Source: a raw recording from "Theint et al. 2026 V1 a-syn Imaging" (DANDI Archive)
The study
Thy1-jRGECO1a mice were injected in primary visual cortex (V1) with alpha-synuclein pre-formed fibrils, which seed aggregates like those of Lewy body dementias, or with a control solution. They were imaged awake through a cranial window over the following months, to ask how cortical alpha-synuclein pathology affects spontaneous and visually evoked activity.

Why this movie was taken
It is one of many recordings in that collection, not picked for its content, and may be uneventful. Mouse 899, awake and head-fixed, 2 months after injection; the file does not say which injection it received. Upper layers of V1, exact depth not given. jRGECO1a, a red calcium indicator, brightens in neurons and their processes when they fire; it does not report aggregates. Left: fluorescence. Right: same field, dF/F over each pixel's 30th percentile in this clip, black 0% to white +65%; faint flickering grain is photon noise. By protocol, gratings drifting in one of 8 directions were shown to the opposite eye for 1 s, with 3 s of gray between; onsets and directions are not in the file. Excerpt 0 to 59.6 s, 150 frames, 0.4 s apart (4 raw 10 Hz frames averaged), rigidly aligned; motion in depth and bleaching uncorrected. Pixels 1.1 µm.

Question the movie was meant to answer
Which neurons or processes, if any, change in fluorescence during grating presentation, when and where?

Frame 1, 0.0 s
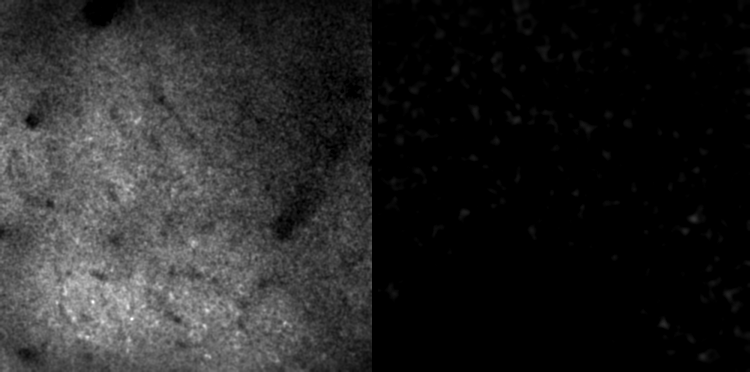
This is the upper cortex of an awake mouse's V1, where jRGECO1a fills Thy1-expressing excitatory neurons and brightens as calcium enters during firing. The plane is mostly neuropil, a fine weave of dendrites and axons too thin to separate here, so its diffuse glow pools many processes. Blood vessels carry no indicator and appear as dark gaps, including a round profile and an oblique trunk, while the broad dimness around the trunk probably reflects absorption by overlying vessels or weaker expression. Few cell bodies stand out. Bright puncta in the most strongly labelled neuropil could be dendrite cross-sections, boutons or autofluorescent granules; they cannot be read as alpha-synuclein aggregates.

In healthy V1, a drifting grating drives thalamic and local excitatory input, and neurons tuned to that direction fire, raising calcium within tens of milliseconds and clearing it over roughly a second. Seeded pathology might alter this drive, but this mouse's injection is unknown.

The network is quiet now: dF/F stays near zero, with only faint scattered grain, mostly in the dimmer tissue where photon noise weighs more. The brightest neuropil sits at or below its baseline, so its strong resting fluorescence reflects indicator content and optical access, not current firing.

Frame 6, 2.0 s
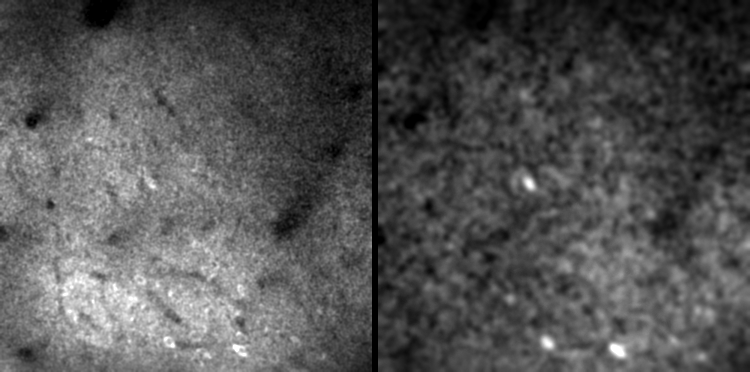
The local network has left its quiet state, with a few neurons firing strongly in turn over a broader rise in neuropil calcium. Two compact, soma-sized cells in the lower tissue light up together by 0.8 s. One strengthens through 1.6 s and is fading by 2.0 s, while its partner has faded by then. A third cell near mid-field becomes strong at 1.6 s, after an oblique process beside it brightened at 1.2 s, and another lower cell appears at 2.0 s. Several show bright rims around dimmer centres, as expected of cytoplasmic indicator excluded from the nucleus.

The neuropil rises widely from 0.8 s and is highest at 2.0 s, probably pooling calcium in many dendrites and axons. The trunk stays darker in dF/F, but its raw fluorescence still gains about 30%, against about 40% in the tissue beside it, so scattered light reaches it and it is no true blank. Vessels and resting cell outlines hold steady, so a large depth shift is unlikely, and it would not explain the staggered cells. A grating, arousal or spontaneous activity could drive this; without onset times, one episode cannot distinguish them.

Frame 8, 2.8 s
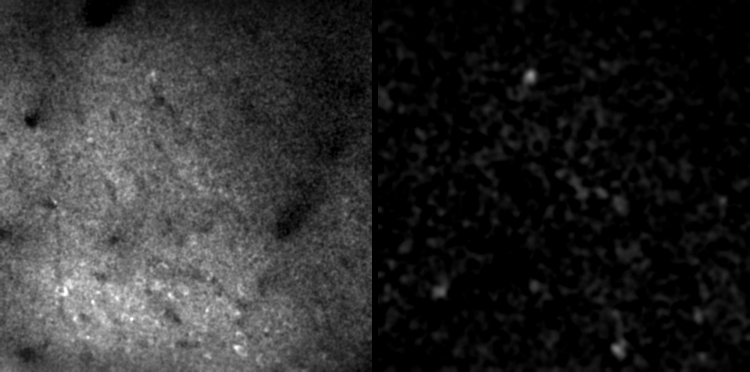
The network is returning to quiet, but not all neurons do so together. The neuropil, raised at 2.0 s, is lower at 2.4 s and back near baseline almost everywhere by 2.8 s, as expected if shared synaptic drive ended and pumps and buffers cleared calcium from many fine processes. The lower cell that was strong at 2.0 s is strongest at 2.4 s and is fading at 2.8 s, so it probably fired longer or later. A new compact source, probably a soma, peaks in the upper tissue beside a small vessel at 2.4 s and is already dimmer at 2.8 s, while a weak cell in the brightly labelled tissue persists.

The mid-field cell and the other lower cell are lost by 2.4 s. In other Thy1-jRGECO1a mice the signal of V1 neurons halves within about 110 to 180 ms of its last visually evoked peak (PMC6181368), so a single 0.4 s step can remove most of a transient once spiking stops. Both the staggered cells and the neuropil drop can therefore be read as activity ending, with no need for a change of plane. The brief rise and fall fits a 1 s grating, but also a spontaneous or arousal-linked episode.

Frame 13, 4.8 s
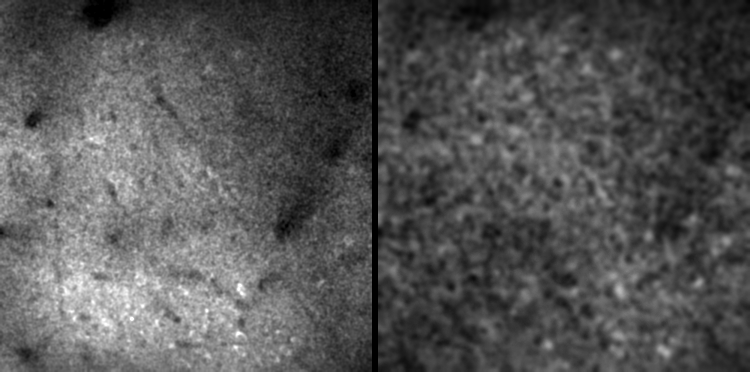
The local network falls quiet and then enters a second, broader rise. Neuropil calcium is lowest at 3.6 s, still low at 4.0 s, begins to climb at 4.4 s, slightly more in the lower tissue, and is raised across almost the whole field by 4.8 s. Such a fast, shared rise probably pools synaptic and spike-driven calcium from many dendrites and axons. A thin oblique process at mid-field stands out slightly, and a compact, probably somatic source beside the brightly labelled tissue strengthens, but no few cells dominate as they did earlier. The trunk and round vessel stay relatively dark.

The upper cell and other sources still bright at 2.8 s are largely gone by 3.2 s, as expected of transients that were already fading in an indicator this fast. Vessels and resting outlines look the same before and during the rise, so motion explains it poorly.

It begins roughly 4 s after the first, matching the grating cycle, though two episodes cannot exclude arousal or spontaneous activity.

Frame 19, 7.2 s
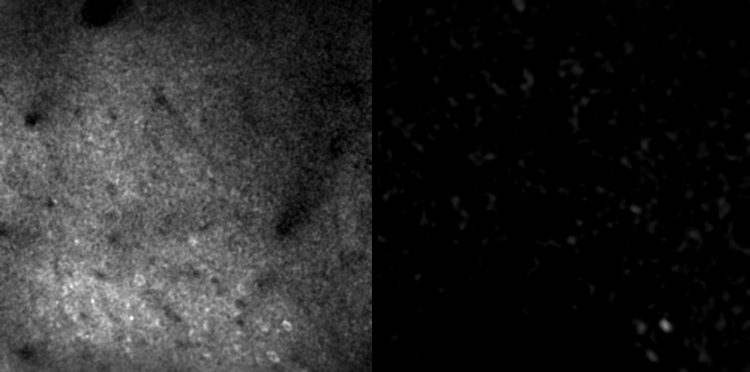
Two neurons that fired earlier fire again, while the shared neuropil signal comes in two closely spaced pulses. The upper source beside the small vessel and the lower cell that were both active at 2.4 s light up together at 6.4 s in the same positions, about 4 s later, so they may share tuning or input. The probable soma beside the brightly labelled tissue is strongest at 5.2 s and still bright at 5.6 s, although the surrounding neuropil has dropped; sustained or recent firing would explain this. A mid-field cell brightens at 6.8 s. Lower cells then appear as a cluster, and two remain as ringed somata at 7.2 s, one still clearly raised in dF/F.

The neuropil falls by 5.6 s, rebounds across the field at 6.0 s and is near baseline by 7.2 s. The dip roughly halves the signal in 0.4 s, which jRGECO1a in these mice can follow, and vessels do not change, so the rebound probably reflects a second volley of synaptic drive rather than a change of plane. A pulse at 6.0 s, between 4 s marks, may be spontaneous, arousal-linked or a late part of a response.

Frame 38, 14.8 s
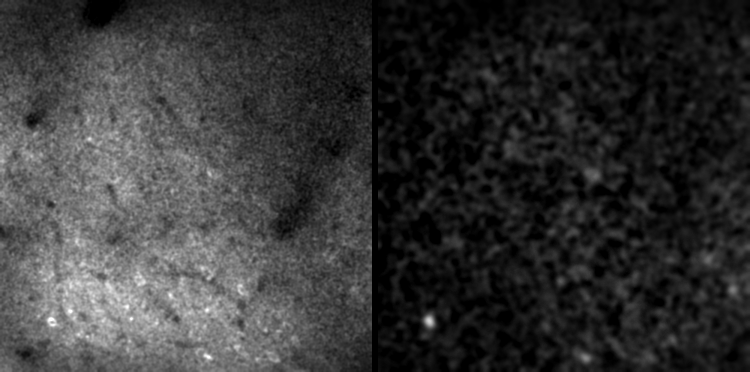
Activity passes between single neurons, then the whole network joins in two brief pulses. The lower cell that fired at 6.4 s is active again from 8.4 s and strong at 10.0 s. A ringed soma in the brightly labelled tissue, near baseline at 7.2 and 11.2 s, lights up at 12.0 s, is the brightest cell in the field at 12.4 s and is fading at 12.8 s; by 13.6 s it is a dim-centred ring near baseline again. Its outline stays visible before and after, so loss of focus explains this poorly; a brief spike burst followed by calcium clearance fits better. A second cell at the edge of the bright tissue is as intense from 12.8 to 13.6 s and fades by 14.0 s. A ringed soma below it then rises from 14.4 to 14.8 s, and the 10.0 s cell returns at 14.0 s.

The neuropil is weak from 8.8 to 10.8 s and silent near 11.6 s, then rises by about 15% at 13.2 and again at 14.0 s, falling close to baseline at 13.6 and 14.4 s. Two volleys of shared drive could do this. Different grating directions could recruit different neurons, but so could spontaneous firing.

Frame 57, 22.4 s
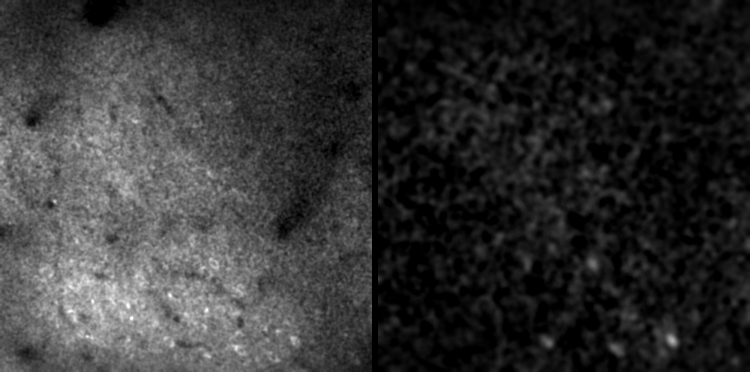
The network moves from a shared neuropil rise, through a silent phase, to very strong firing of individual neurons. The ringed soma bright at 14.8 s is near baseline by 16.0 s, when another lower cell is strong. Neuropil calcium builds from 15.2 s and is highest at 16.4 to 16.8 s, about 20% up and raised almost everywhere except over the trunk, with several lower cells active; it ebbs from 17.2 s. By 18.4 s nearly the whole field is at or below baseline.

From 19.6 s two neighbouring somata in the brightly labelled tissue brighten, and at 20.0 to 20.4 s they are among the brightest cells so far, with weaker cells around them and one near an upper vessel. The neuropil stays low, especially in the upper tissue, so these neurons probably fired spike bursts without comparable activity across the network. Shared tuning or local excitation could group them, but neither is shown.

One has lost more than half its signal by 20.8 s and both are near baseline by 21.2 s, dimming in place as expected of clearance in a fast indicator. Only a few weak lower cells remain at 22.4 s. Without onset times, the burst cannot be assigned to a grating.

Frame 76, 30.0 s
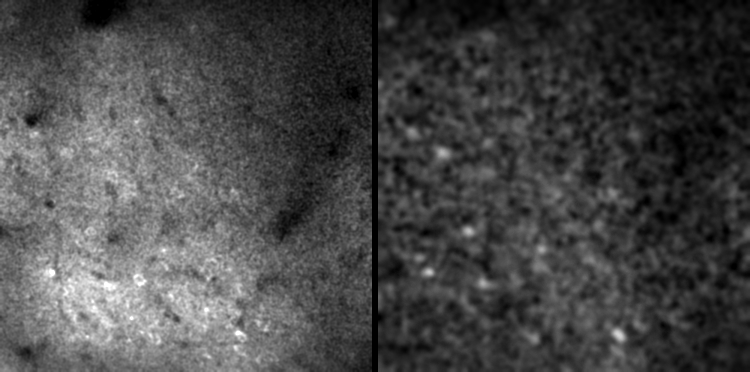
The network passes through another shared rise, a deep lull and a partial recovery, with different neurons standing out in each phase. Upper sources lead: one near the top and another in the upper tissue brighten at 23.6 s and are strongest at 24.0 s, when the neuropil is almost silent. At 24.8 and 25.2 s neuropil calcium is up about 20%, this time more in the upper tissue than in the brightly labelled lower tissue, so synaptic drive may have been uneven. It falls through 25.6 s and is low by 26.0 s; at 26.4 s a few compact, probably somatic sources stand over a slight rise.

At 27.6 s the neuropil is near or below baseline, most deeply in the lower tissue, yet a few lower cells are strong, as sparse firing would give. The recurrent cell near the lower edge is strongest at 28.4 s with a modest neuropil pulse. At 29.2 to 29.6 s the edge cell seen at 13.6 s fires again. By 30.0 s the lower-edge cell has faded, a probable neighbour is bright, and scattered cells accompany modest neuropil activity. A ringed soma in the bright tissue is visible at both 28.8 and 30.0 s with little dF/F, so its visibility reflects indicator content rather than a new burst.

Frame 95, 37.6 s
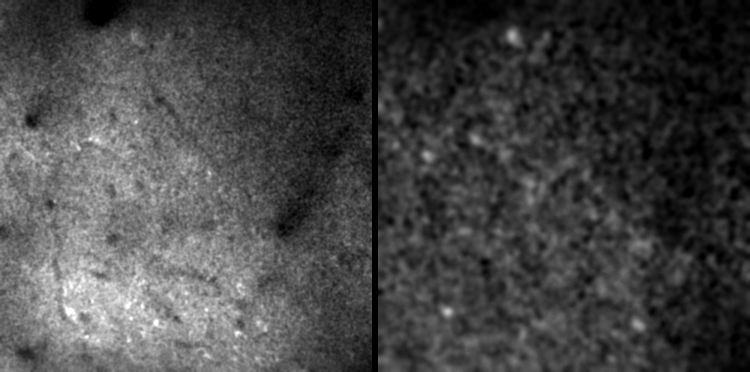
Weak shared activity leaves a few strongly active neurons standing alone before the network recovers. At 30.4 s a soma at the edge of the brightly labelled tissue is intense, and it is still bright at 30.8 s. At 31.2 s neuropil calcium is at or below baseline almost everywhere, yet another soma, deeper in the bright tissue, is strong, a ringed neighbour is weaker, and fainter sources lie beyond them. This cell sits next to, not on, the ringed soma seen at 30.0 s, so it is probably a different neuron. Their turns follow within 0.8 s of each other, with vessels unchanged, so staggered spike bursts are the simplest reading.

All are gone by 32.0 s, when the whole field is silent. The recurrent lower-edge cell fires at 34.0 s over a slight neuropil rise and is nearly gone at 34.4 s. Another lower cell is clear at 35.2 s, strongest at 35.6 s and lost by 36.4 s. From 36.8 s neuropil calcium climbs, and at 37.2 to 37.6 s it is modestly raised nearly everywhere except around the trunk, with compact sources near the top, in the upper tissue and in the lower tissue. Shared synaptic drive could explain this, but no grating onset can be assigned.

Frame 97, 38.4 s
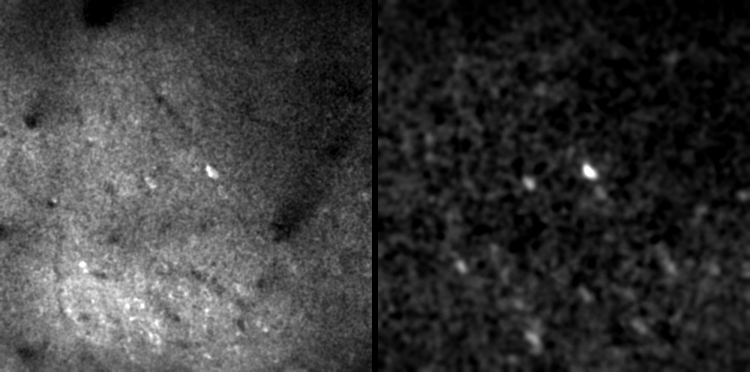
The shared rise swells and then falls while strong firing passes between two mid-field neurons. By 38.0 s neuropil calcium is higher than at 37.6 s almost everywhere except around the trunk, and one compact, probably somatic source at mid-field is intense. By 38.4 s that cell is weaker, and a second one nearer the dim tissue has become the brightest in the field. They occupy separate positions and the first remains faintly visible, so these are probably different neurons with staggered spike bursts rather than one displaced cell.

In the lower tissue, one cell already raised at 37.6 s strengthens at 38.0 s and is faint at 38.4 s, while a neighbour stays moderately active. The upper sources disappear.

The neuropil loses roughly half of its rise within 0.4 s. Calcium clearance and an indicator that halves in under 0.2 s in this kind of mouse (PMC6181368) can carry such a fall if shared drive pauses, and vessels keep their outlines, so a change of plane is not needed. Tuned visual drive or spontaneous firing both remain possible.

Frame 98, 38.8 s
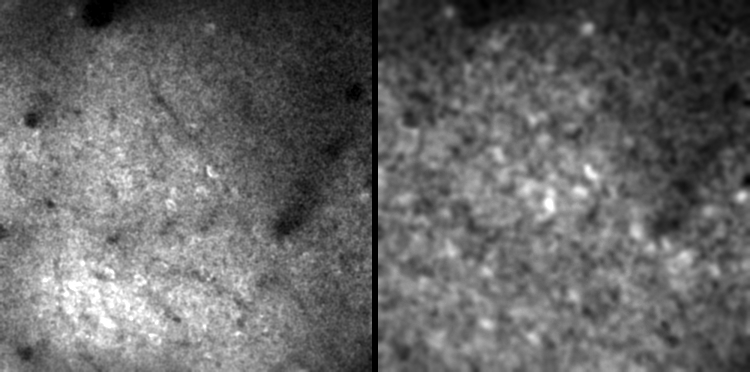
Shared drive returns, so the dip at 38.4 s was a pause between two pulses. The neuropil is bright again across most of the field within one 0.4 s step, about 30% above baseline and higher than at 38.0 s, least around the trunk and in the dim upper tissue. Synaptic and spike-driven calcium can load many dendrites and axons this fast. Resting structure is as sharp as before; a round vessel in the dim tissue now stands out because the neuropil around it has brightened more than its lumen.

The neuron at the edge of the dim tissue is past its peak: an intense filled spot at 38.4 s, it has lost well over half of its local signal and is now a crescent, as expected when a decaying transient lets the indicator-poor nucleus show. A separate mid-field cell, near baseline at 38.4 s, becomes comparably bright, with weaker neighbours, and has probably just fired. The order of these cells shows staggered firing, but two neurons are too few to call it activity spreading. No grating onset can be assigned.

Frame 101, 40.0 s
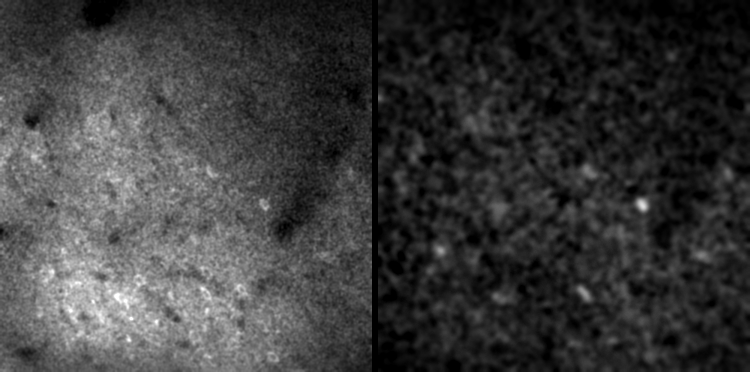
This pulse is now ending, with neuropil calcium falling stepwise over 1.2 s: first beside the trunk and in the dim upper tissue, later in the brightly labelled tissue, until most of it is close to baseline at 40.0 s. The fall is slower than the dip at 38.4 s and slower than the indicator needs, so shared synaptic drive probably wanes gradually rather than stopping.

One soma in the brightly labelled tissue is intense at 39.2 s, weaker at 39.6 s and faint at 40.0 s without moving, a plausible spike burst followed by clearance. A ringed neuron beside the trunk appears at 39.6 s and remains the brightest as the neuropil quiets, so it probably fired later or longer. Sources near the small upper vessel are brief.

The neuron at the edge of the dim tissue is weak at 39.2 s and slightly brighter at 39.6 s, which could be a few further spikes. A roughly 2 s episode with two pulses could contain a grating response, spontaneous activity or both.

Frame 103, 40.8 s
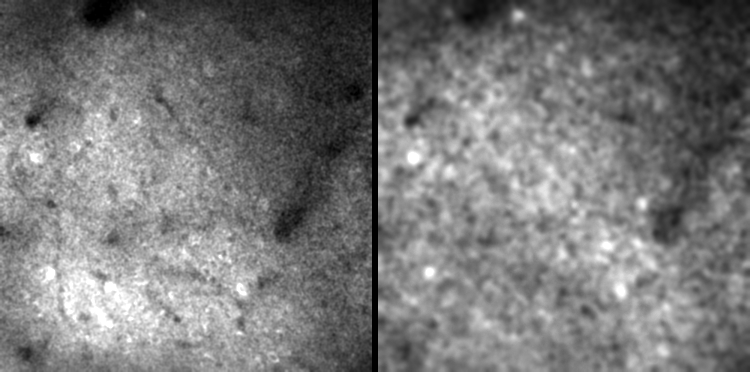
The network enters its largest shared rise so far, almost as soon as the last one ended. Neuropil calcium climbs from near baseline at 40.0 s to a partial rise at 40.4 s, weakest in the dim upper tissue, and by 40.8 s it is nearly 40% up and high nearly everywhere, least around the trunk. Renewed synaptic drive, reaching many dendrites and axons at once, could load them this fast.

Two compact, probably somatic sources, one near the small upper vessel and one beside the brightly labelled tissue, become intense at 40.8 s where only weaker, elongated signals lay nearby at 40.4 s. Several mid-field cells are brief, while the ringed neuron beside the trunk fades from its peak. Vessels and resting outlines do not change measurably, so these are better read as neurons joining the volley than as neurons brought into view.

This rise fits the grating cycle: it falls 16 s after the rise at 24.8 s and 36 s after the one at 4.8 s, whole multiples of 4 s. The pulses at 38.0 and 38.8 s do not fit that phase, so spontaneous or arousal-linked drive may have added to a visual response.

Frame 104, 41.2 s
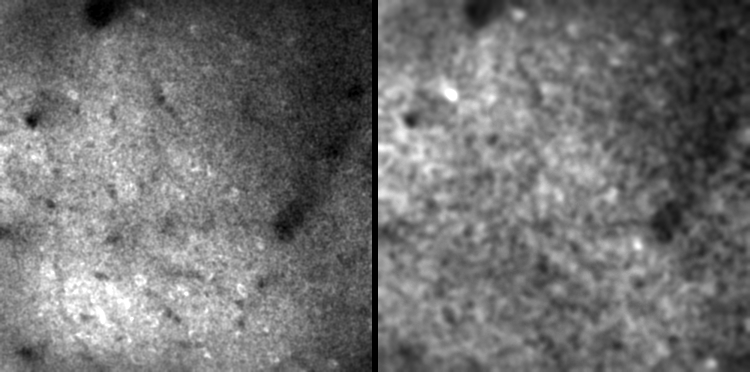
The network still carries the shared rise, but different neurons now stand out of it. Neuropil calcium remains raised across much of the field, about 35% up, somewhat lower in the lower tissue and at mid-field and strongest in the upper tissue away from the trunk. Since the indicator would lose much of its signal within 0.4 s if input stopped, drive to many dendrites and axons is probably continuing.

The two intense sources, near the small upper vessel and beside the bright tissue, no longer stand out from their surroundings. A short burst that ended at 40.8 s would explain this, because the signal can fall by more than half in one step. In the lower tissue, a cell that was bright and filled is now a ring near baseline, as expected when its transient fades and the indicator-poor nucleus shows again. Vessel outlines vary no more than photon noise allows.

A compact, slightly elongated source on the other side of that vessel becomes intense. It is probably a different neuron or a thick process that has just fired.

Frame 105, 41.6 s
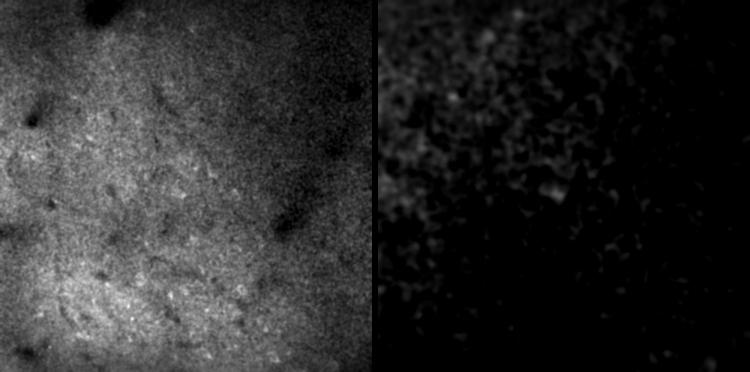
The shared calcium signal drops out within 0.4 s, leaving most of the network at or below baseline: synaptic drive has probably ended abruptly across the field. About a sixth of the rise remains, measured from the quietest level seen so far. That is steep, but it is what an indicator halving every 110 to 180 ms, as reported for Thy1-jRGECO1a mice (PMC6181368), would leave after 0.4 s. Vessels and resting outlines show no measurable change, so a shift of the plane is not required.

Weak neuropil activity persists in the upper tissue away from the trunk, where it was strongest at 41.2 s, while the lower tissue is nearly silent. This fits clearance from a higher starting level, or input that ended slightly later there.

The intense source by the upper vessel remains as a faint spot in almost the same place, so it is probably the same neuron or process, its transient fading. An elongated mid-field source also stays weakly raised; nothing clearly starts firing.

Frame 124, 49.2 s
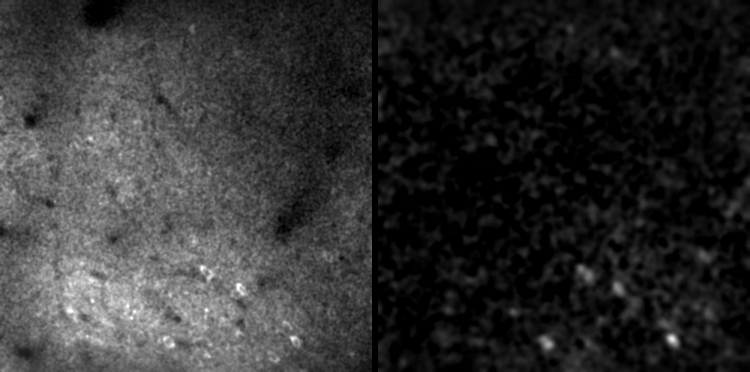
The drop at 41.6 s is followed by near silence from 42.0 to 44.0 s, so the shared episode did end. Sparse firing then punctuates the lull. One lower cell lights up at 44.4 s and a cell at the edge of the bright tissue at 44.8 s, the site of the burst at 12.8 s. At 45.2 to 45.6 s a ringed soma in the upper tissue and one lower cell are strongly raised over weak neuropil activity; a second lower cell follows, strongest at 46.0 s. All dim in place over about a second and are near baseline or only weakly raised at 46.8 s.

The two lower cells light up again at 48.8 to 49.2 s in the same positions, while the upper soma does not, so these are probably the same neurons firing twice; the same two sites were active together at 0.8 s. Two ringed neighbours at the edge of the brightly labelled tissue join them, one raised from 48.4 s, suggesting a build-up. The neuropil rises only slightly, so few neurons are probably driven.

The 3.2 to 3.6 s repeat is close to the grating cycle and could reflect cells responding to more than one direction. Spontaneous bursts within a small ensemble fit too.

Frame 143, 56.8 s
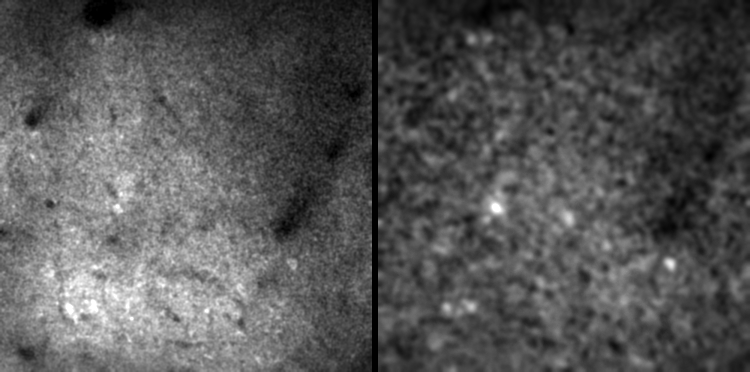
The network moves from sparse firing into a series of separate shared pulses. The four cells lit at 49.2 s are fading or lost by 50.4 s, as neuropil calcium rises mainly in the lower and middle tissue, only to fall by 50.8 s. Broad rises then come at 52.8, 54.0 to 54.4, 55.2 to 55.6 and 56.8 s, the last about 20% up, and between them the neuropil returns to or below baseline, at 54.8 and from 56.0 to 56.4 s. Such repeated volleys, 1.2 to 1.6 s apart, are too frequent to be one grating response each; arousal or spontaneous bursts may add to visual drive.

The recurrent lower-edge cell fires at 53.6 s. The soma in the brightly labelled tissue that burst at 12.4 s lights up again at 54.0 s and is intense at 54.4 s, with weaker cells in the upper tissue. By 54.8 s it has dimmed in place, and at 55.6 s it is a ring near baseline, so a spike burst and clearance are likely.

By 56.8 s different neurons stand out: a mid-field soma with a weaker neighbour, a cell below the trunk and a pair in the bright tissue.

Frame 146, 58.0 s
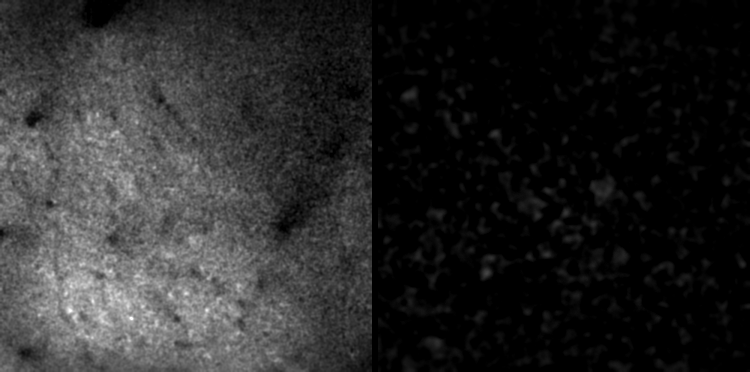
The pulse at 56.8 s dies away: neuropil calcium falls across the whole field over 1.2 s, leaving nearly all of it at or below baseline at 58.0 s. The fall is uneven, steep by 57.2 s, slight by 57.6 s, then steep again, as waning synaptic drive with calcium clearance and jRGECO1a decay could produce. Each step is slower than the indicator itself allows, and vessels do not change measurably, so depth motion is not needed.

The mid-field soma, its neighbour and the cell below the trunk are weak or lost by 57.2 s, as expected if their spike bursts had already ended. A pair of probable somata near the top of the field behaves differently: one strengthens at 57.2 s, is faint at 57.6 s and gone by 58.0 s, so it probably fired later. The same sites were bright at 25.2 s. Weak lower sources at 57.2 and 57.6 s are brief. No strong new firing accompanies the final silence, and no grating offset can be assigned.

